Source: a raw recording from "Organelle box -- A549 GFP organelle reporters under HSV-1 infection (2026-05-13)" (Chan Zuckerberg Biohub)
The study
The archive filmed live A549 human lung adenocarcinoma cells, each well carrying one GFP-tagged organelle marker, either uninfected or given mCherry-tagged herpes simplex virus 1 (HSV-1) at MOI 3. For this marker there are 16 infected fields (well C4) and 9 uninfected fields (well D4), with the same layout and fixed contrast. Fields of one well may overlap and are not independent replicates.

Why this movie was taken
It is one infected field from a systematic collection, not chosen for what it shows. Top left: GFP-tagged EEA1, marking early endosomes, as a maximum projection that may not span the cells' depth. Top right: label-free phase reconstructed from brightfield, one plane. Bottom left: viral mCherry, which fills infected cells, one plane. Bottom right: Hoechst (DNA), one plane. Spinning-disk confocal, 0.352 µm per pixel; 8 frames at 0, 3, 6, 9, 12, 15, 18 and 21 h after virus addition. Cells can move, divide or detach unseen between frames. Fluorescence is reduced in size and shown with gamma 0.7; the brightest parts can saturate. Bleaching, drift and focus are not corrected.

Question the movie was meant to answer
The record states none; one can ask whether EEA1 signal, cell shape, nuclei and viral mCherry change over 21 h, and how they compare with uninfected fields.

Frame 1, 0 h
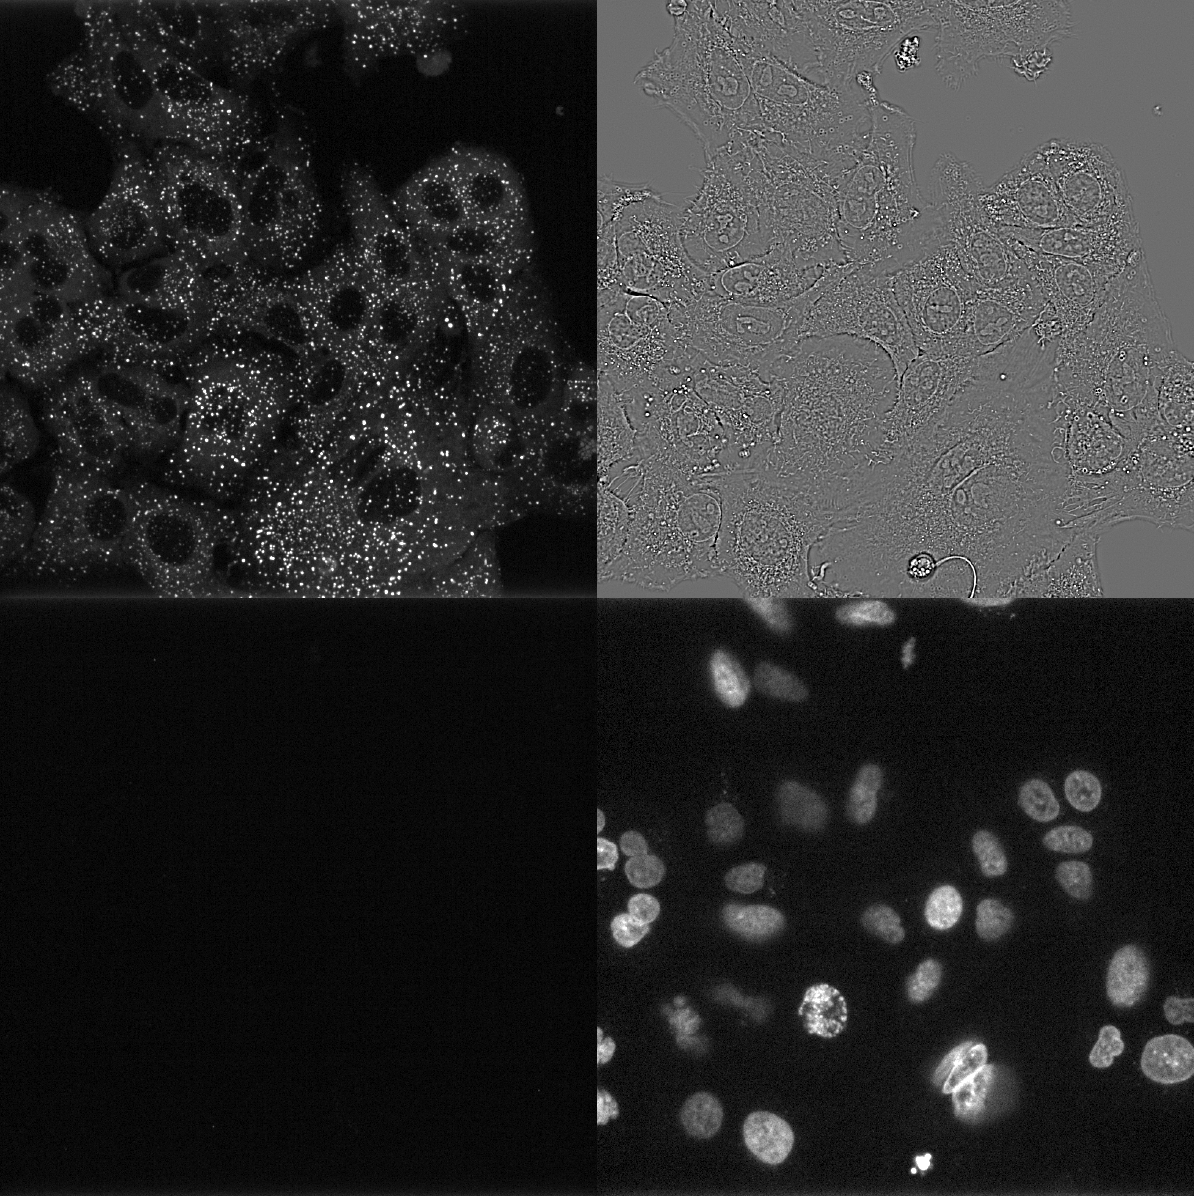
These A549 lung epithelial cells are sorting cargo through early endosomes, the first stop for material taken in at the surface. EEA1 is known from other work to be recruited by Rab5-GTP and the lipid PI3P, and it tethers incoming vesicles so that they fuse. GFP-EEA1 accordingly marks many separate puncta across each cytoplasm, over a dim haze that is probably unbound protein, while most nuclei exclude it. Cells differ: a very large, spread cell with overlapping or lobed nuclei carries especially abundant, bright endosomes, which may reflect its size or its expression level.

HSV-1 enters by fusing at the plasma membrane or after endocytosis, depending on cell type, then sends its genome to the nucleus for transcription and replication. The experiment tests whether the endosomes, cell shape and nuclei change as infection proceeds. At MOI 3, about 95% of cells should receive at least one infectious particle if delivery is random.

For now the viral program is silent: no cell shows mCherry above background, as expected before viral gene expression, though this cannot show whether virions have bound or entered. The cells are flat and attached in a patchy sheet, and most nuclei are smooth ovals. One has coarse, bright chromatin clumps, possibly early mitosis, and a few are lobed or irregular, so the population was already varied before any viral effect.

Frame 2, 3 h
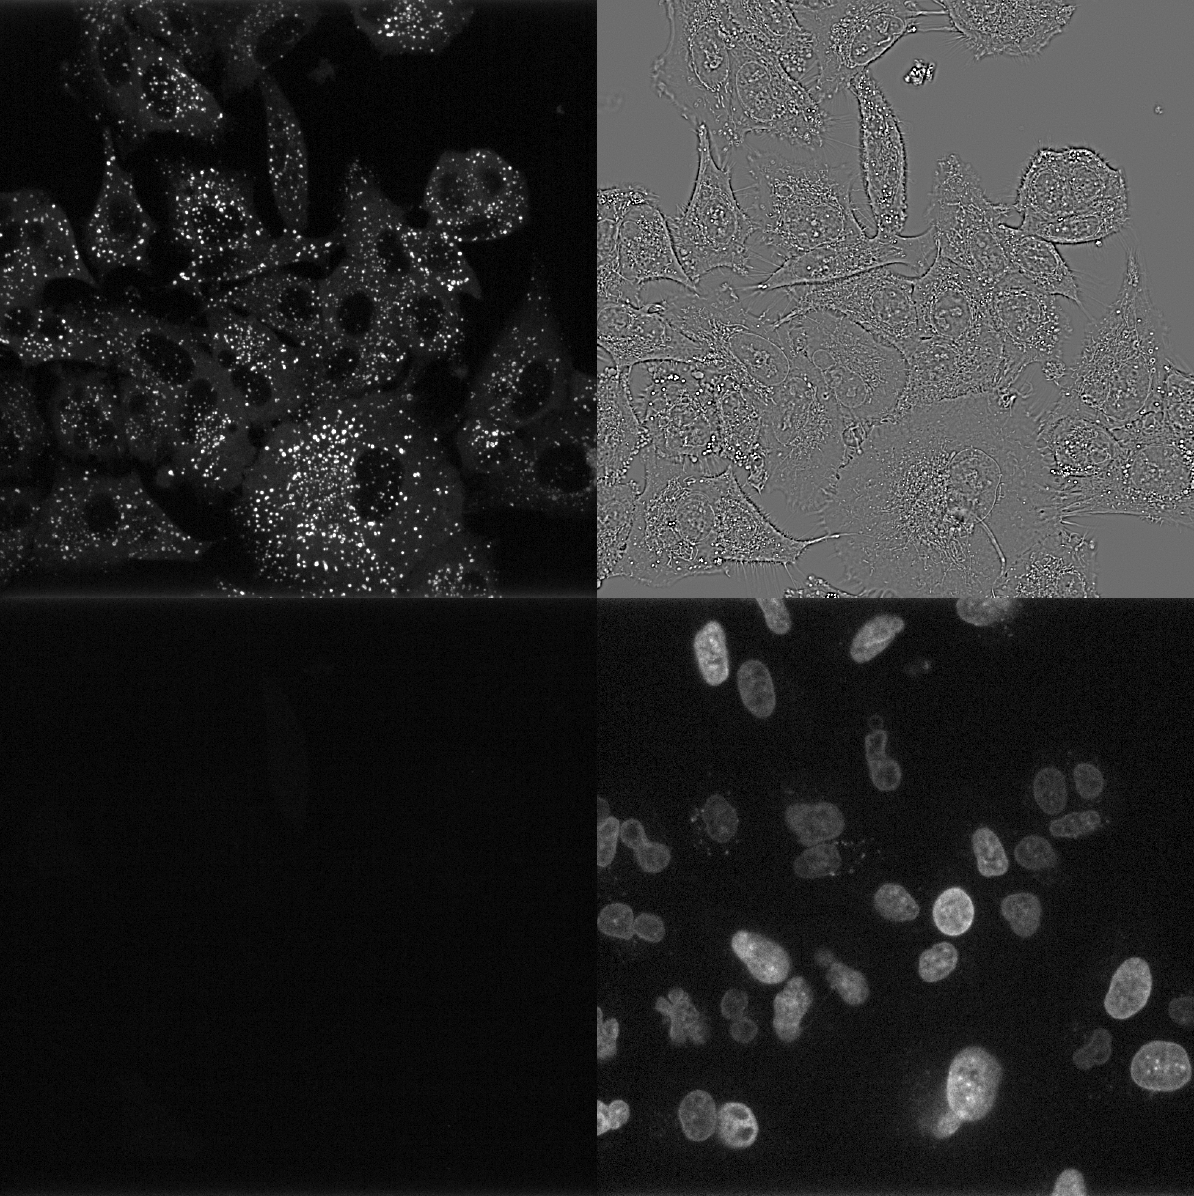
Many cells are pulling in their edges. Gaps have opened in the sheet, and some cells have become tapered or compact, with fine retraction fibres still attached. This suggests altered adhesion or actomyosin tension. Three uninfected fields stayed spread or advanced into their gaps over the same hours, so ordinary migration is unlikely to explain it, although the virus well may also have been handled differently.

Early endosomes look fewer and brighter: detected puncta per cell area fall by about a quarter, and the giant cell has gathered many beside its nucleus. Two other infected fields show the same drop, while uninfected cells lose at most 7% and their puncta do not brighten. Homotypic fusion or inward transport could do this; in HSV-1-infected fibroblasts early endosomes gather beside the nucleus as infection advances (PMC7948757). Cell thickening could contribute.

The first viral expression is just detectable: a spindle-shaped cell and a broad cell at the sheet's lower edge carry mCherry faintly above background throughout, and a third may. The spindle cell's lobed nucleus has a DNA-poor interior and brighter rim, and a nucleus in the broad cell has opened dark interior pockets, compatible with early viral remodelling. Cells still dark may nevertheless have taken up virus.

Two smoother nuclei lie near where the clumped one was, so that cell probably divided unseen, supporting the earlier guess of mitosis.

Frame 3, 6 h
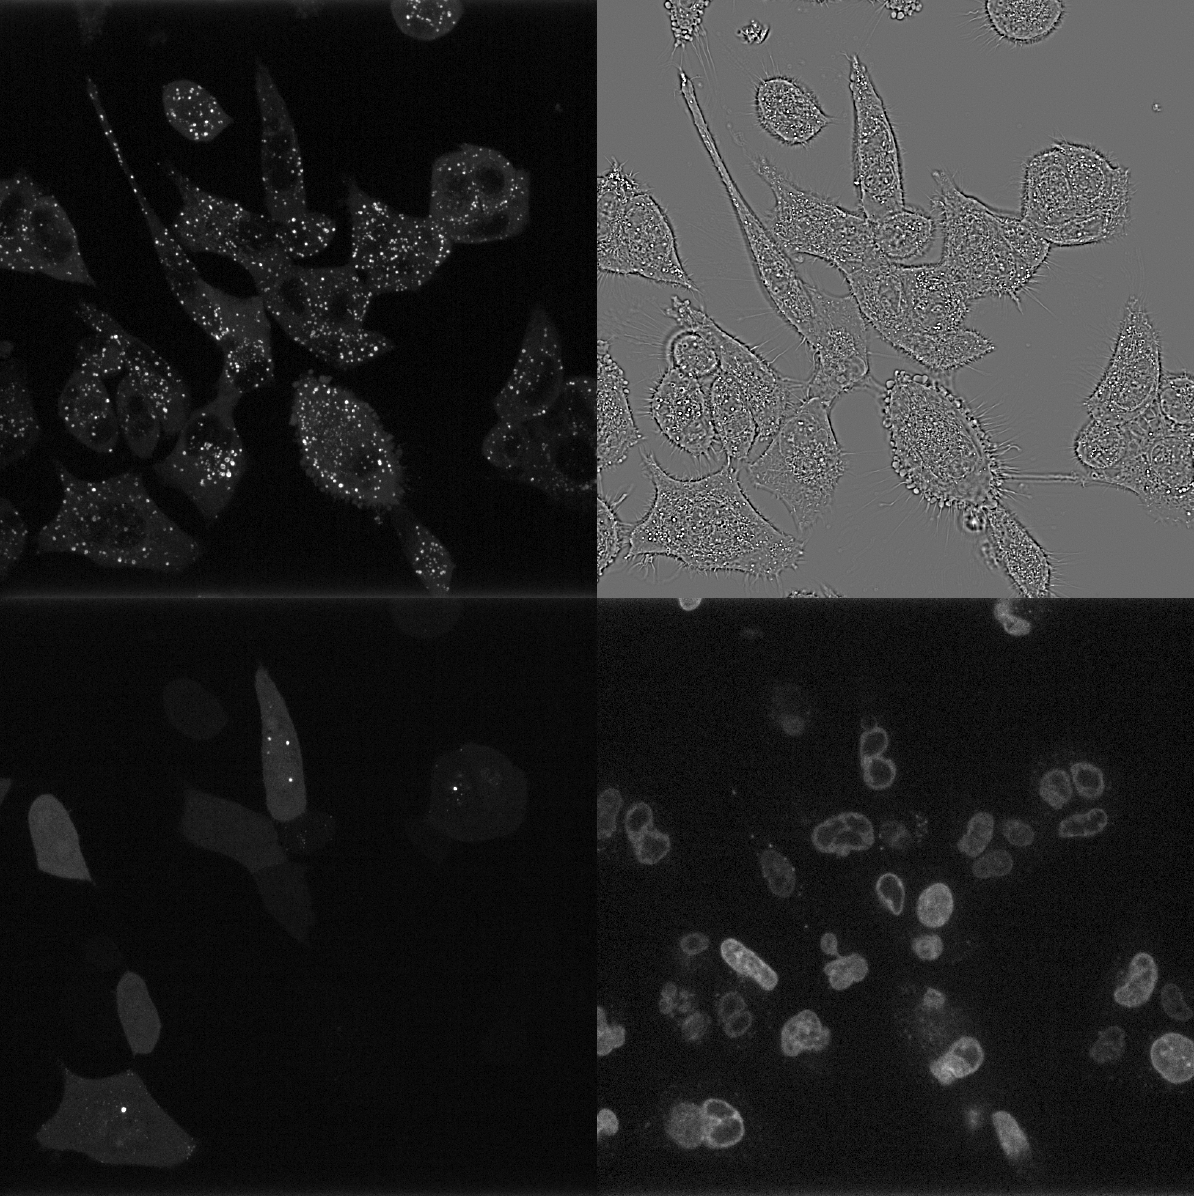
HSV-1 gene expression is now under way in roughly a dozen cells. mCherry fills them at very different levels, probably because entry and viral gene expression started at different times. The spindle cell and the broad lower cell, faint at 3 h, are now clearly positive, so those signals were real.

In most of the mCherry-positive cells, Hoechst-stained DNA has withdrawn into a thin nuclear rim around dark interiors. Viral replication compartments are known to push host chromatin outward (PMC6832731), which fits here, although viral DNA is not labelled. Several well-textured nuclei lie in mCherry-dark cells. A few positive cells also hold bright mCherry spots over or beside the nucleus, possibly aggregated reporter.

The sheet has broken into separate, compact cells. The giant cell shrank sharply, leaving retraction fibres and a blebbed margin, yet it remains mCherry-dark. One of its nuclei already has a dark interior inside a Hoechst rim, so infection before detectable reporter is a likely reason for its contraction. Uninfected cells at this hour remain flat and joined, which also favours a viral effect, though different handling of the wells is not excluded.

EEA1 endosomes persist in positive and dark cells alike. The giant cell's puncta look smaller and less clustered, weakening the earlier idea of progressive fusion.

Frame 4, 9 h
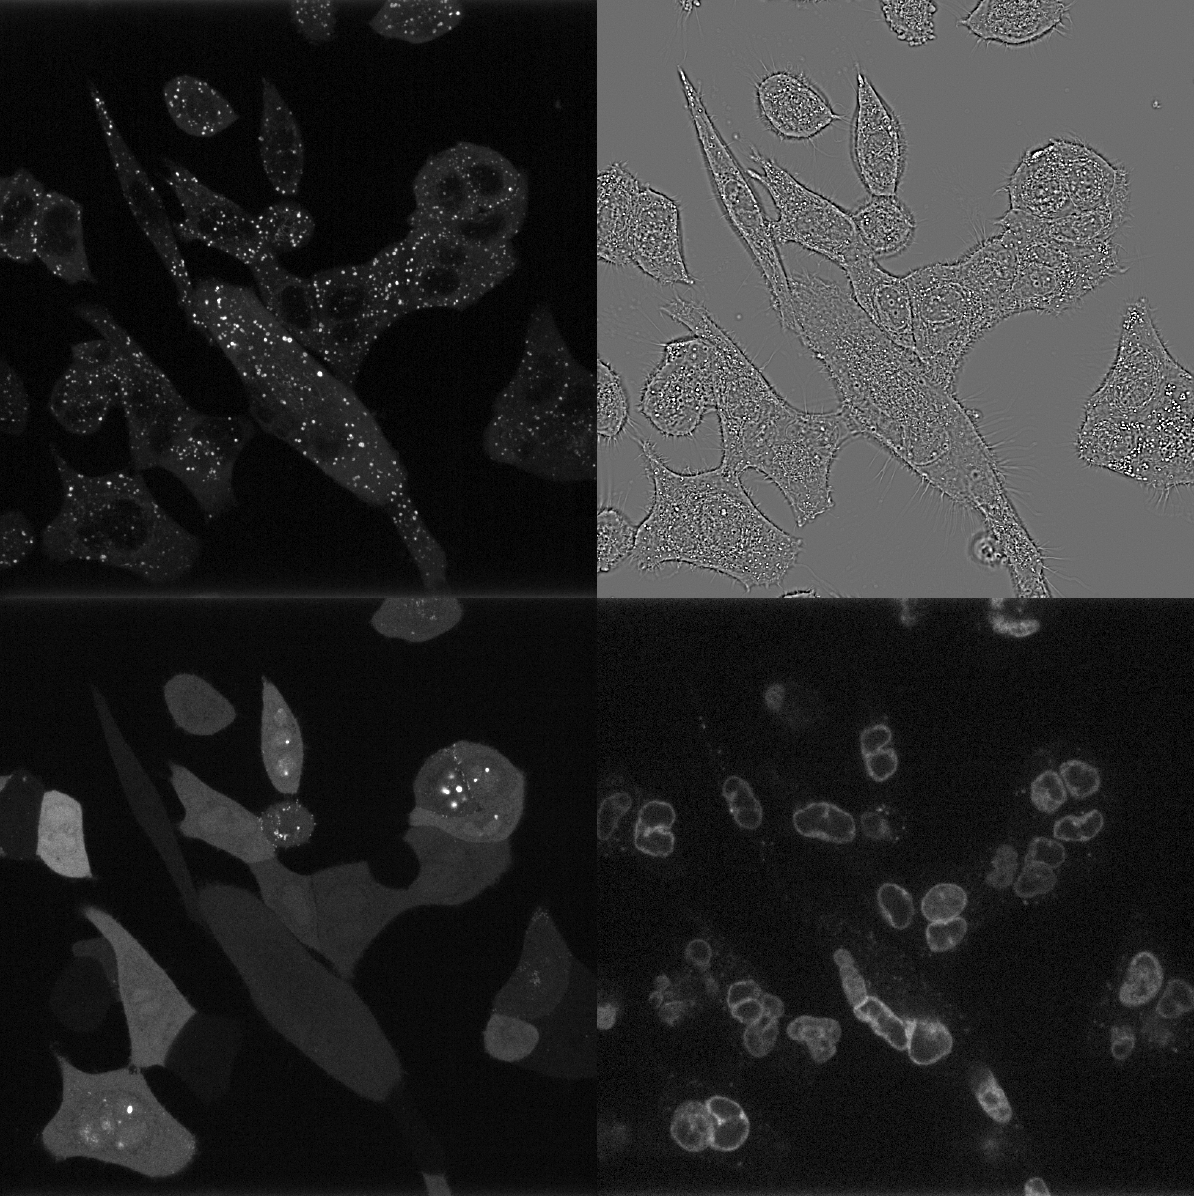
HSV-1 gene expression has spread to nearly every cell and intensified in those that started first. The giant cell is now mCherry-positive, so infection before detectable expression probably explains its earlier contraction and its rimmed nucleus.

That contraction was reversible: the giant cell has lost its blebs and lengthened, and several neighbours have spread out again. It now occupies the place of a dark neighbour that was a separate cell at 6 h. A lobed, textured nucleus resembling that neighbour's lies inside the giant cell's outline, and mCherry runs evenly across it with no border. Fusion is therefore more likely than simple overlap, though one plane cannot prove it. Elsewhere, abrupt mCherry steps between touching cells argue against widespread fusion.

More nuclei, including a second one in the giant cell, now have Hoechst rims around dark interiors, fitting growing replication compartments; the lobed nucleus does not. In some early expressors mCherry is also brighter over the nuclei, with larger, more numerous spots. A small rounded cell carries peripheral spots too, so nuclear aggregates cannot explain them all; attached or internalised particles are possible.

EEA1 puncta persist even in strongly positive cells, so early endosomes have not collapsed at this stage.

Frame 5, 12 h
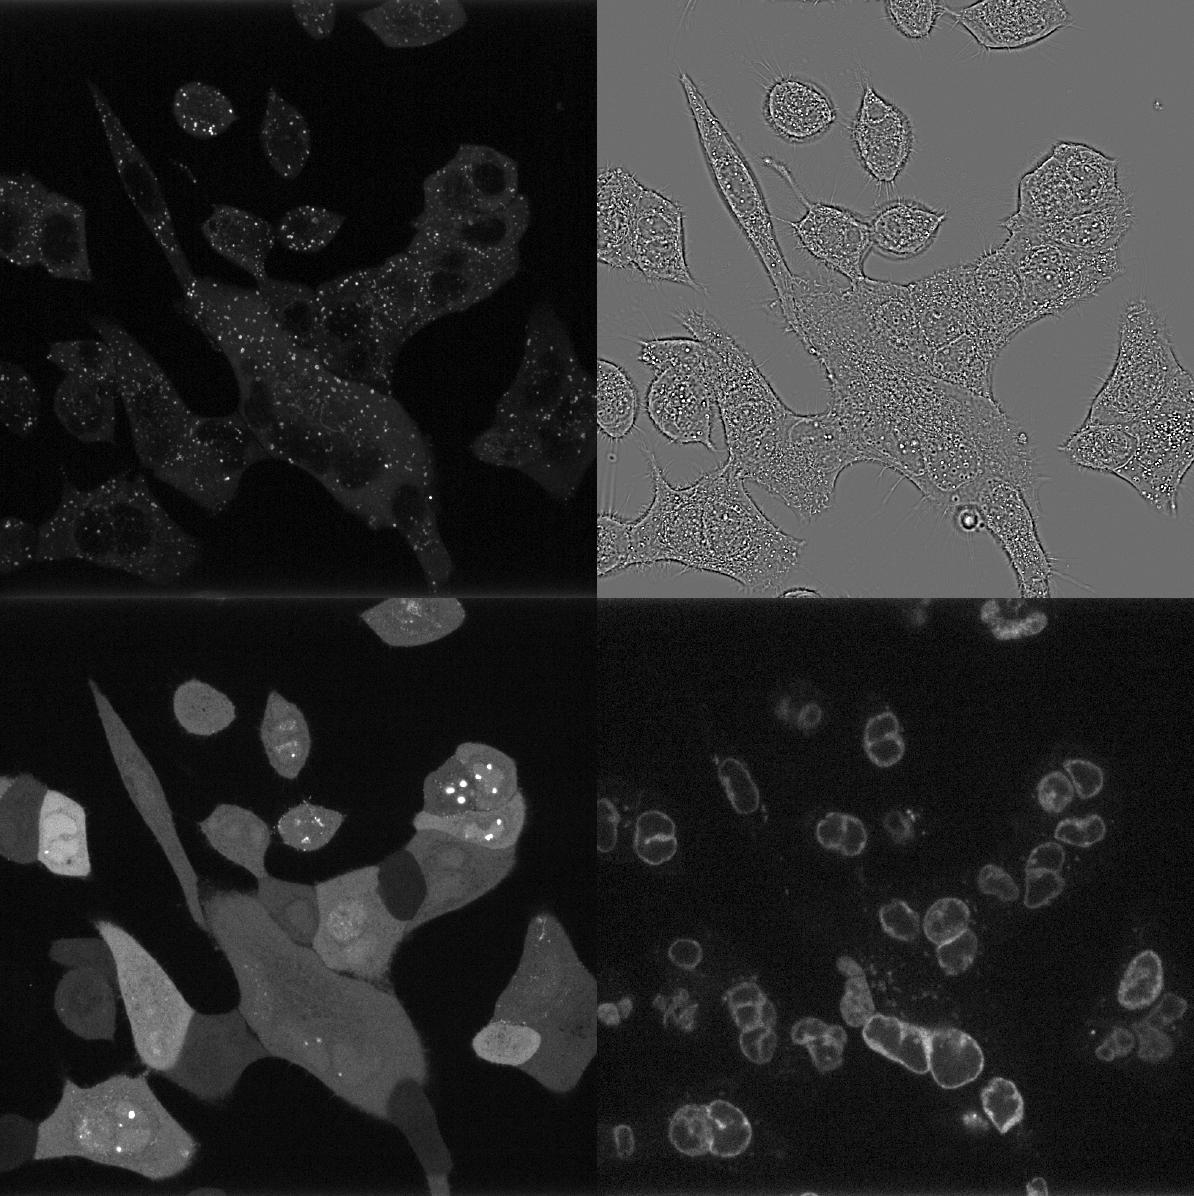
HSV-1 expression is deepening rather than newly spreading: mCherry has risen in most cells, including the giant cell and the long thin one. A weakly expressing cell now stands out between brighter neighbours, and the sharp boundaries again argue against widespread fusion.

The giant cell's two rimmed nuclei have swollen, with Hoechst confined to rims and strands, while the lobed nucleus beside them stays textured even though even mCherry surrounds it. If all three share one cytoplasm, replication is advancing nucleus by nucleus. A compact nucleus in the dim cell at its tail has also enlarged and become clearly rimmed. Growing replication compartments probably drive this, as in other cells where infected nuclei enlarge between 8 and 12 h (PMC6832731), and strong reporter is evidently not required. Reporter is also concentrating over several nuclei, granular in one and band-like in the spindle cell; nuclear viral assembly or aggregation could explain it.

The giant cell has broadened further, while a small rounded cell has spread and its neighbour has shortened, leaving a thin tail. Infected cells therefore still remodel their adhesions.

EEA1 puncta are finer and dimmer in the giant cell and several others. Puncta in uninfected cells imaged at the same times keep their brightness, so bleaching alone cannot explain it. Reduced membrane recruitment, smaller endosomes or less EEA1 are possible, and flattening may contribute; discrete endosomes remain.

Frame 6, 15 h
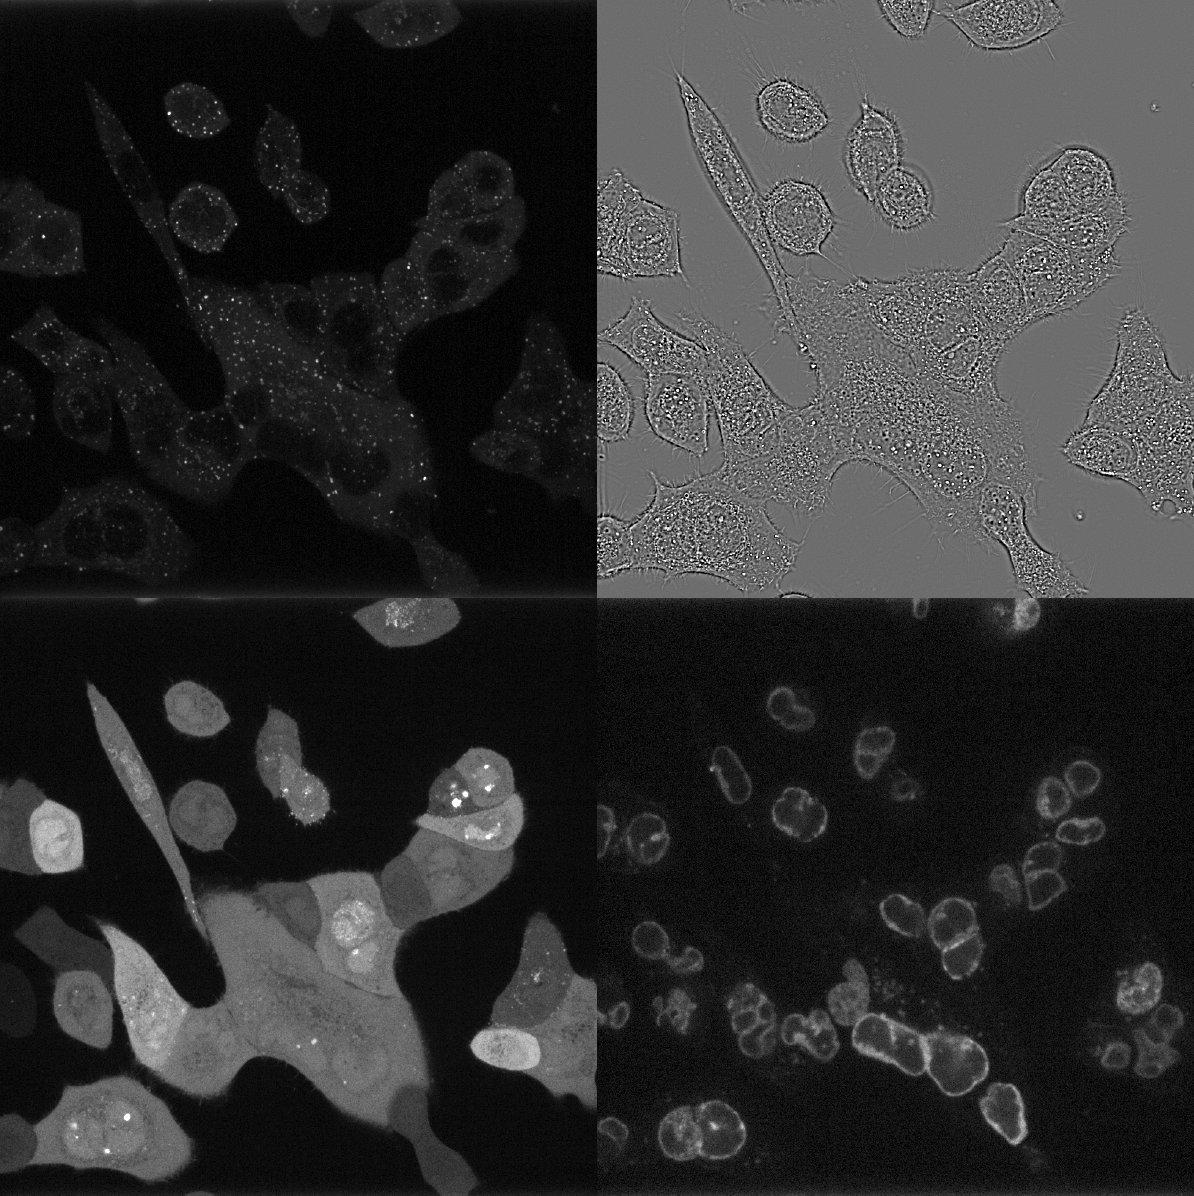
HSV-1 expression keeps rising, but unevenly. The dim cell against the giant cell's flank has nearly tripled its mCherry and now matches the giant. Later expression could explain this, and mixing through a fusion pore is possible, though a faint border remains. To the right, a pair that looked uniform has separated into a brighter and a dimmer cell, so those two are not freely sharing cytoplasm.

Reporter concentrates further over nuclei in the cell above the giant one, coarsely granular in one nucleus and smooth with one small spot in its partner, and now in the long thin cell, fitting maturing viral compartments or aggregation. The bands in the spindle cell have faded and it looks slightly dimmer; a changed focal plane or lost reporter could do this. The small rounded cell now overlapping it has become the brighter of the two.

The thin-tailed cell has let go of its neighbours and rounded up, while the giant cell stays spread and intact.

EEA1 puncta are dimmer across many cells without a compensating rise in cytoplasmic haze, so simple release from membranes seems insufficient. Uninfected cells keep their puncta, which makes infection a likelier cause than bleaching; viral host shutoff may be lowering the protein, though synthesis is not measured.

